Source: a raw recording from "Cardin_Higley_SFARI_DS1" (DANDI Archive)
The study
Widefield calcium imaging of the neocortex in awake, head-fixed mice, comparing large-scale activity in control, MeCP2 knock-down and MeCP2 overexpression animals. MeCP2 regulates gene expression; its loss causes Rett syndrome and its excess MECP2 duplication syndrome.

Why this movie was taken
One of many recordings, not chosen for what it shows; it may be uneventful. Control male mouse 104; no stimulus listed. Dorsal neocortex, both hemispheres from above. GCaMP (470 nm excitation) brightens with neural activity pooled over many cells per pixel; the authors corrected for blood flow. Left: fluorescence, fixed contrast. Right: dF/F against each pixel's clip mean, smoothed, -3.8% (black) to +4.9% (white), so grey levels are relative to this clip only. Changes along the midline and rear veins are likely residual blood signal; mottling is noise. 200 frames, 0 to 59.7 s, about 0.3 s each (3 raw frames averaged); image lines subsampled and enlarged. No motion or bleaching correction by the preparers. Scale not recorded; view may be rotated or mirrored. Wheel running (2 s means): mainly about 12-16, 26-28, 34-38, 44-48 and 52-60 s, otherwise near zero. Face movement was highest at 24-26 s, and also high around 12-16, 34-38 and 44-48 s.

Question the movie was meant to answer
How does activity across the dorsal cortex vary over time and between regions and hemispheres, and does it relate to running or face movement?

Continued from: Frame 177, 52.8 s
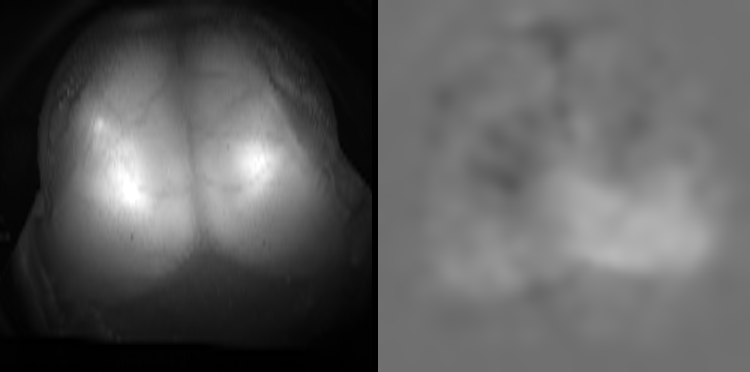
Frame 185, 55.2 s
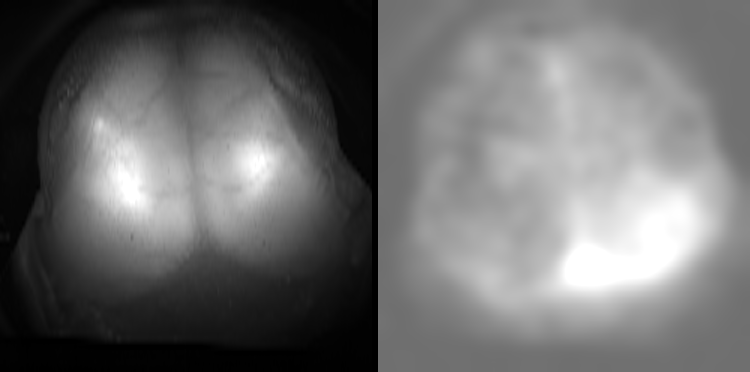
Visual cortex probably fires in two waves during the run, the second strongly one-sided. At 53.1 s the posterolateral area that lagged at 52.8 s catches up and both sides reach about 3% above their clip average, so the earlier asymmetry was mostly a brief lead. That wave fades by 53.7 s, when most cortex settles about 1 to 2% up and one central patch, probably limb somatosensory and motor cortex, stands out modestly before fading.

From 54.9 s the posterolateral cortex that led at 52.8 s rises again, and by 55.2 s it averages about 5%, past the display limit in places, while its counterpart reaches only about 2%. Shared running-related arousal cannot alone explain such a difference. In other work locomotion increases responses to visual stimuli in visual cortex (PMC5030095), so unequal visual input, perhaps from gaze, may be amplified here.

The rear confluence stays flared from 53.1 s, and residual blood signal probably adds to the medial rear part. Its flare precedes the second burst by almost 2 s, which makes the lateral part better evidence of firing.

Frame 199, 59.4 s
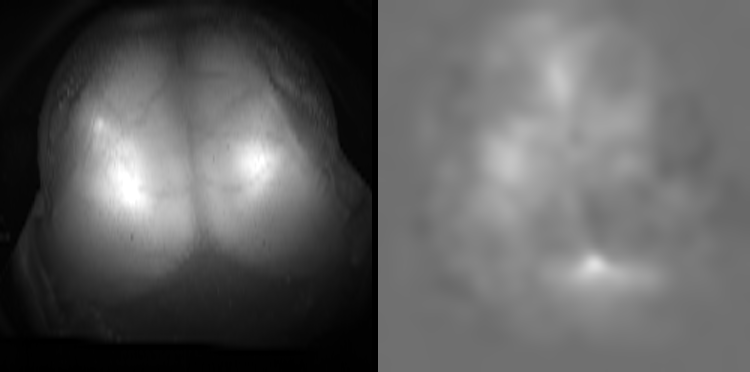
Visual cortex ends its one-sided burst, and activity passes to central cortex before fading, although the reported run continues. The burst peaks at 55.5 s, at about 5.5%, then by 55.8 to 56.1 s its focus lies farther forward, perhaps in higher visual or posterior somatosensory areas, still above 4%. At 55.8 s its medial rear part has shrunk and the midline and confluence have faded, so a vascular flare cannot explain the lateral burst. Local excitatory connections could carry activity forward, or whisker input could add to it.

By 56.7 s that burst has collapsed and paired central patches, probably limb somatosensory and motor cortex, stand out, one side stronger. The confluence flares then, but the stronger patch stays near 3.8% at 57.3 s after that flare fades, supporting real firing.

Both patches sink to 1 to 2% by 58.5 s, as does most cortex. At 59.1 s the stronger one fires again alone, to about 3%, as the same patch did late in runs at 15.3 and 37.2 s, while lateral and posterior cortex opposite fall to about average. By 59.4 s most cortex is near average and this patch is fading from its second burst. Running therefore does not hold cortex high, and brief one-sided central bursts punctuate it; uneven limb use or posture might trigger them.

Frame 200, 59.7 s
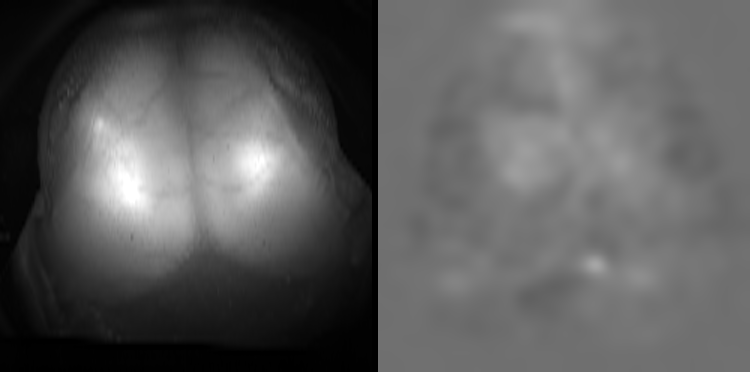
The stronger central patch, probably limb somatosensory and motor cortex, ends its one-sided burst, losing about half of its excess in 0.3 s, and is now only about 1 to 1.5% above its clip average. Its partner keeps weak spots near 1%, so the two sides are closer to matched. Lateral cortex, already slightly low in the partner's hemisphere, now slips just below average on the other side too, while posterior cortex stays near average. Firing in the limb-related network is probably easing as calcium is cleared and GCaMP dims, although running is still reported. The 2 s average could hide a pause in stepping.

The rear confluence and frontal midline fade in the same step, so residual blood signal may exaggerate the fall, but the patch was already declining, so this is not a single-frame flicker. The clip ends before rest, so whether this patch would sink into a deep trough, as after the bouts ending near 28 and 38 s, cannot be seen.

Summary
Neurons across both hemispheres share thalamic, callosal and neuromodulatory input, so dorsal cortex mostly rose and fell together; GCaMP reported this as pooled calcium. At rest, cortex swung below average until 10.5 s. It stepped up at 10.8 and 11.7 s and peaked at 12.3 s near the first run. It sank by 18.0 s, jumped at 24.3 s during strong face movement without running, peaked at 26.4 s, and rebounded at 29.7 s after the wheel had stopped. Paired central patches, probably limb somatosensory and motor cortex, stood out in the first two peaks and became focal lows at 32.1 s and from 38.1 to 43.2 s. One of them fired alone late in three runs (15.3, 37.2 and 59.1 s). The runs at 34-38 and 44-48 s brought only modest rises. In the last run, posterior, probably visual, cortex fired from 52.8 s, with a one-sided burst at 54.9 to 56.1 s, before central cortex took over at 56.7 s. Veins often changed alongside, so residual blood signal probably inflated many steps; the vessels did not measurably shift sideways.

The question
The movie answers this largely. Activity varied over seconds, and matching areas of the two hemispheres were strongly correlated (0.94 to 0.98). Regions separated at 12.3, 39.3 and 55.2 s, and hemispheres at 15.3, 16.5, 37.2, 55.2 and 59.1 s. Averaged in the 2 s behaviour windows, cortical level followed face movement closely (r = 0.85) and running less closely (r = 0.67); face movement still predicted it once running was removed (partial r = 0.73), but running added little beyond face movement (0.26). Another recording of this mouse and one of another control gave running correlations of 0.88 and 0.86, so the weaker link to running is not general. Within bouts the match was loose: cortex was near average at 34.8 s inside a movement window and again at 59.7 s during running, and the fastest run gave a small rise. The 2 s averages cannot give lead or lag. The rear confluence followed face movement even more closely (0.93), so blood signal could contribute to these correlations; in mice with inert GFP, locomotion alone changes fluorescence by about 1% (PMC12119086). One control animal says nothing about MeCP2.

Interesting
1. Central patches swung furthest both ways, about 1.4 times the cortical average, sometimes outlasting broad rises (27.9 and 47.7 s) and forming the deepest troughs after some runs (32.1 and 39.3 s). A second recording of the same mouse shows the same 1.4-fold swings and low patches after runs. Limb-related networks may rebound into inhibition or lose sensory feedback, but strong indicator signal there could enlarge the swings. Confidence is moderate for the pattern and low for the cause. Paw tracking, area mapping and interneuron imaging could test it.

2. One hemisphere's posterior cortex led at 16.5, 35.4, 52.8 and 55.2 s, while the other's central patch fired alone at 15.3, 37.2 and 59.1 s. At 55.2 to 55.5 s the posterior burst reached about 5% or more, against 2 to 3% opposite, and its focus then moved forward. Unequal visual or whisker input, or uneven limb use and posture, could explain these biases. Confidence is moderate that they are neuronal, because they are focal and do not follow the vein flares. Repeating runs in darkness with eye, paw and whisker tracking would help.

3. Cortex switched state within 0.3 s at 10.8, 11.7 and 24.3 s, each in or next to a window of raised face movement. This could reflect abrupt arousal, and a sideways brain shift does not explain it. Confidence is low to moderate because veins flipped in the same steps, although their gain in light was smaller than that of central cortex. An activity-independent fluorophore, faster face and pupil records, and acetylcholine sensors could separate firing from blood signal.

